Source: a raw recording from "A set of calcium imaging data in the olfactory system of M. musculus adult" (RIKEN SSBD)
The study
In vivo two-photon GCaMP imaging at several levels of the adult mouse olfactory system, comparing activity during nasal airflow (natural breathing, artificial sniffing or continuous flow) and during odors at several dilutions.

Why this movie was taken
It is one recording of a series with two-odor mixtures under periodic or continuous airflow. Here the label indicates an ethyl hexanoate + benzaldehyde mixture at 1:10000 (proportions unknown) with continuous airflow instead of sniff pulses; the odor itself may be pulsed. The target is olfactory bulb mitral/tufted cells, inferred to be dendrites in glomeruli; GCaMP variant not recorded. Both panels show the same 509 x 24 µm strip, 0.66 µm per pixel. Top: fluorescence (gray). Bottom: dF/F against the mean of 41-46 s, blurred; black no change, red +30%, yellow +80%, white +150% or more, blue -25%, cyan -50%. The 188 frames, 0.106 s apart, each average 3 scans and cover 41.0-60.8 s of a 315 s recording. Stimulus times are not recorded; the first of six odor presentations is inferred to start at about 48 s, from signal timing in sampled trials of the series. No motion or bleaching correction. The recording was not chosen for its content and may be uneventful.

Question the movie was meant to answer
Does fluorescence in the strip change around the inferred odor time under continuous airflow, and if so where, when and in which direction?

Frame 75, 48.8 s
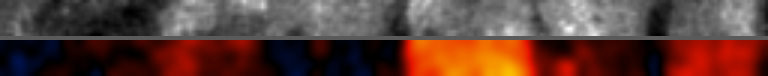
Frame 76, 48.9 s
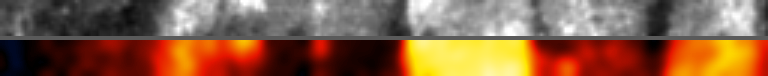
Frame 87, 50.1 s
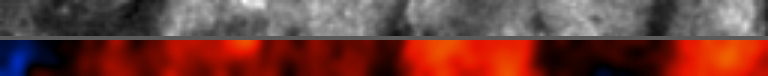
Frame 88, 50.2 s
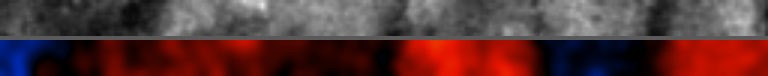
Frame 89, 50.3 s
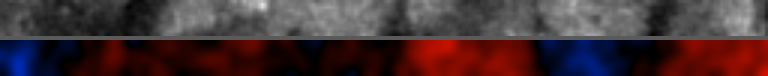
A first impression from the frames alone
Odor response under steady flow still comes in two waves 0.6 s apart, with the central glomerulus peaking between them. Peaks at 49.1 and 49.7 s with a trough near 49.4 s were measured in the notes. The interval equals the 0.6 s pre-odor rhythm reported for the sniff-pulsed recordings, although that rhythm is largely absent before odor here. Two peaks in one response cannot establish an oscillation. Possibilities are a two-pulse odor delivery, residual breathing through the nose, or a circuit with its own 0.6 s timescale in which early glomeruli excite inhibition that later relaxes. The central glomerulus peaking near 49.3 s, when its neighbours ease, fits release from lateral inhibition, but a simple latency difference would look the same.

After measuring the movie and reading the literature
Two-wave odor response, probably two odor pulses
In mouse smell-processing clusters under air labelled as steady, the first odor response comes in two waves about 0.6 seconds apart; the same pair appears with pulsed air, so the odor was probably delivered in two pulses, though no record of its delivery exists to prove it.

What decides the cause is missing: no odor valve, airflow or sensory terminal record comes with these movies. The cause below is therefore inferred; only the waves are seen.

The strip crosses several glomeruli, the knots where sensory axons meet mitral and tufted cell dendrites. Air is labelled as flowing steadily through the nose instead of in sniffs. The first odor response still comes in two waves. The leading glomerulus peaks at 49.05 and 49.66 s, with a dip of 27% between, 7.6 times the pre-odor variability. By a threshold of three such units, 3 of 6 glomerular regions show the pair here, and 20 of 24 over four movies. Saturation does not explain it, nor does averaging three scans over a single odor step (0 of 5000 simulations for each of three traces). Each movie excerpt holds only the first of six presentations, so repeats within a recording are unknown.

The pair is not special to steady flow: it occurs in 2 of 2 continuous and 2 of 2 periodic recordings, with leader intervals of 0.58-0.61 s against a sniff period of 0.60 s. In the periodic recordings the waves follow the sniff cycle. In the continuous ones no such rhythm is found before odor, as reported for steady airflow in rats. I judge it about 70% likely that odor was given in two sniff-timed pulses in steady air. Output cells are known to follow odor pulses at near-constant flow (PMC9145232); if so, nothing new remains.

Several measurements weaken this. The similarity of whole waveforms, which I first relied on, hardly separates two waves from one plateau in this movie. Its dips are shallower than in the matching periodic movie in 4 of 5 non-central regions, though the other pair of movies shows no such bias. One glomerulus has intervals of only 0.50-0.56 s. The central glomerulus shows a later bump in three movies, of 4.2 units in the other continuous one. A circuit rhythm thus keeps about 12%, and residual airflow pulsing about 13%.

The central glomerulus does peak between the waves, at 49.26 s, but it starts 0.19 s late, peaks before its neighbours' trough and has a weak second bump. In 2 of 2 continuous movies a lag of about 0.15 s describes it, and such latency differences are ordinary. In the periodic movies it is synchronous once and nearly silent once, so inhibition of it is not excluded.

The likely source paper could not be opened. Its Methods should say whether the odor was pulsed.

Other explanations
1. Residual 0.6 s pulsing of the airflow, from pump or breathing: about 13%. For: interval. Against: at 1.675 Hz the continuous movies show amplitude 0.003-0.04, not a distinctive frequency (rank up to 0.87), versus 0.04-0.27 in the periodic ones; band power 10-12% (flat 7%) versus 67-75%. A ripple that moves odor but evokes no baseline response is possible.

2. Bulb circuit with its own 0.6 s timescale (burst, inhibition, rebound): about 12%. For: seen under air labelled steady in 2 of 2 movies; shallower dips in this movie; late bumps in the central glomerulus. Against: matches the sniff period; leader stops after two. Untested: sensory terminals, GABA block, longer odor.

3. On and off responses to one odor step: about 4%. Against: the same pair under sniffed air.

4. Release of the central glomerulus from lateral inhibition, judged separately: about 10%. Against: it rises while its neighbours are at or near peak, peaks before their trough, and has a second bump; same lag in continuous 29. For: it hardly responds in periodic 32, where the lag is -0.14 to -0.16 s at r 0.53-0.68, and is synchronous in periodic 30 (lag 0.03-0.05 s), so its timing is not fixed and some inhibition is possible.

5. Saturation, averaging, motion or splicing: not the cause.

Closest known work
PMC9145232 (nearest; opened in passages): mouse mitral/tufted cells couple to 2 and 20 Hz odor pulses with total flow held about constant. Same: output cells follow odor pulses at near-constant delivered flow. Differs: electrophysiology in breathing mice; no imaging of glomeruli. Left as new if odor was pulsed here: nothing beyond an imaging example.

PMC3027679 (opened in passages): continuous nasal airflow gives no slow rhythm in tracheotomised rats. Same: no baseline rhythm under steady flow. Differs: rat field potentials, odorless air.

PMC6597857 (opened in passages): mitral/tufted calcium responses differ widely in latency. Same: late central glomerulus. Differs: single artificial inhalations.

PMC13330860 (opened in passages): human bulb theta aligned by one sniff; nearest to the circuit reading. Differs: human surface recording, faster rhythm.

PMC7378796 (opened in passages): sniff locking in mitral/tufted calcium signals. Differs: breathing animals.

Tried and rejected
- Saturation and single step plus 3-scan averaging as the source of the dip: rejected.
- Global flicker: no leader-sized dip in dark regions, though gap traces are noisy.
- Hidden baseline rhythm in the continuous movies: not found by a test that finds it in both periodic ones.
- Waveform correlation as proof of two pulses: withdrawn; the single-plateau null fits this movie nearly as well.
- 'No third wave in any glomerulus': narrowed to the leader.
- Central glomerulus as antiphase: not favoured in the continuous movies; its lag changes sign in periodic 32.
- One motion script failed and was replaced.
- Source paper not found.

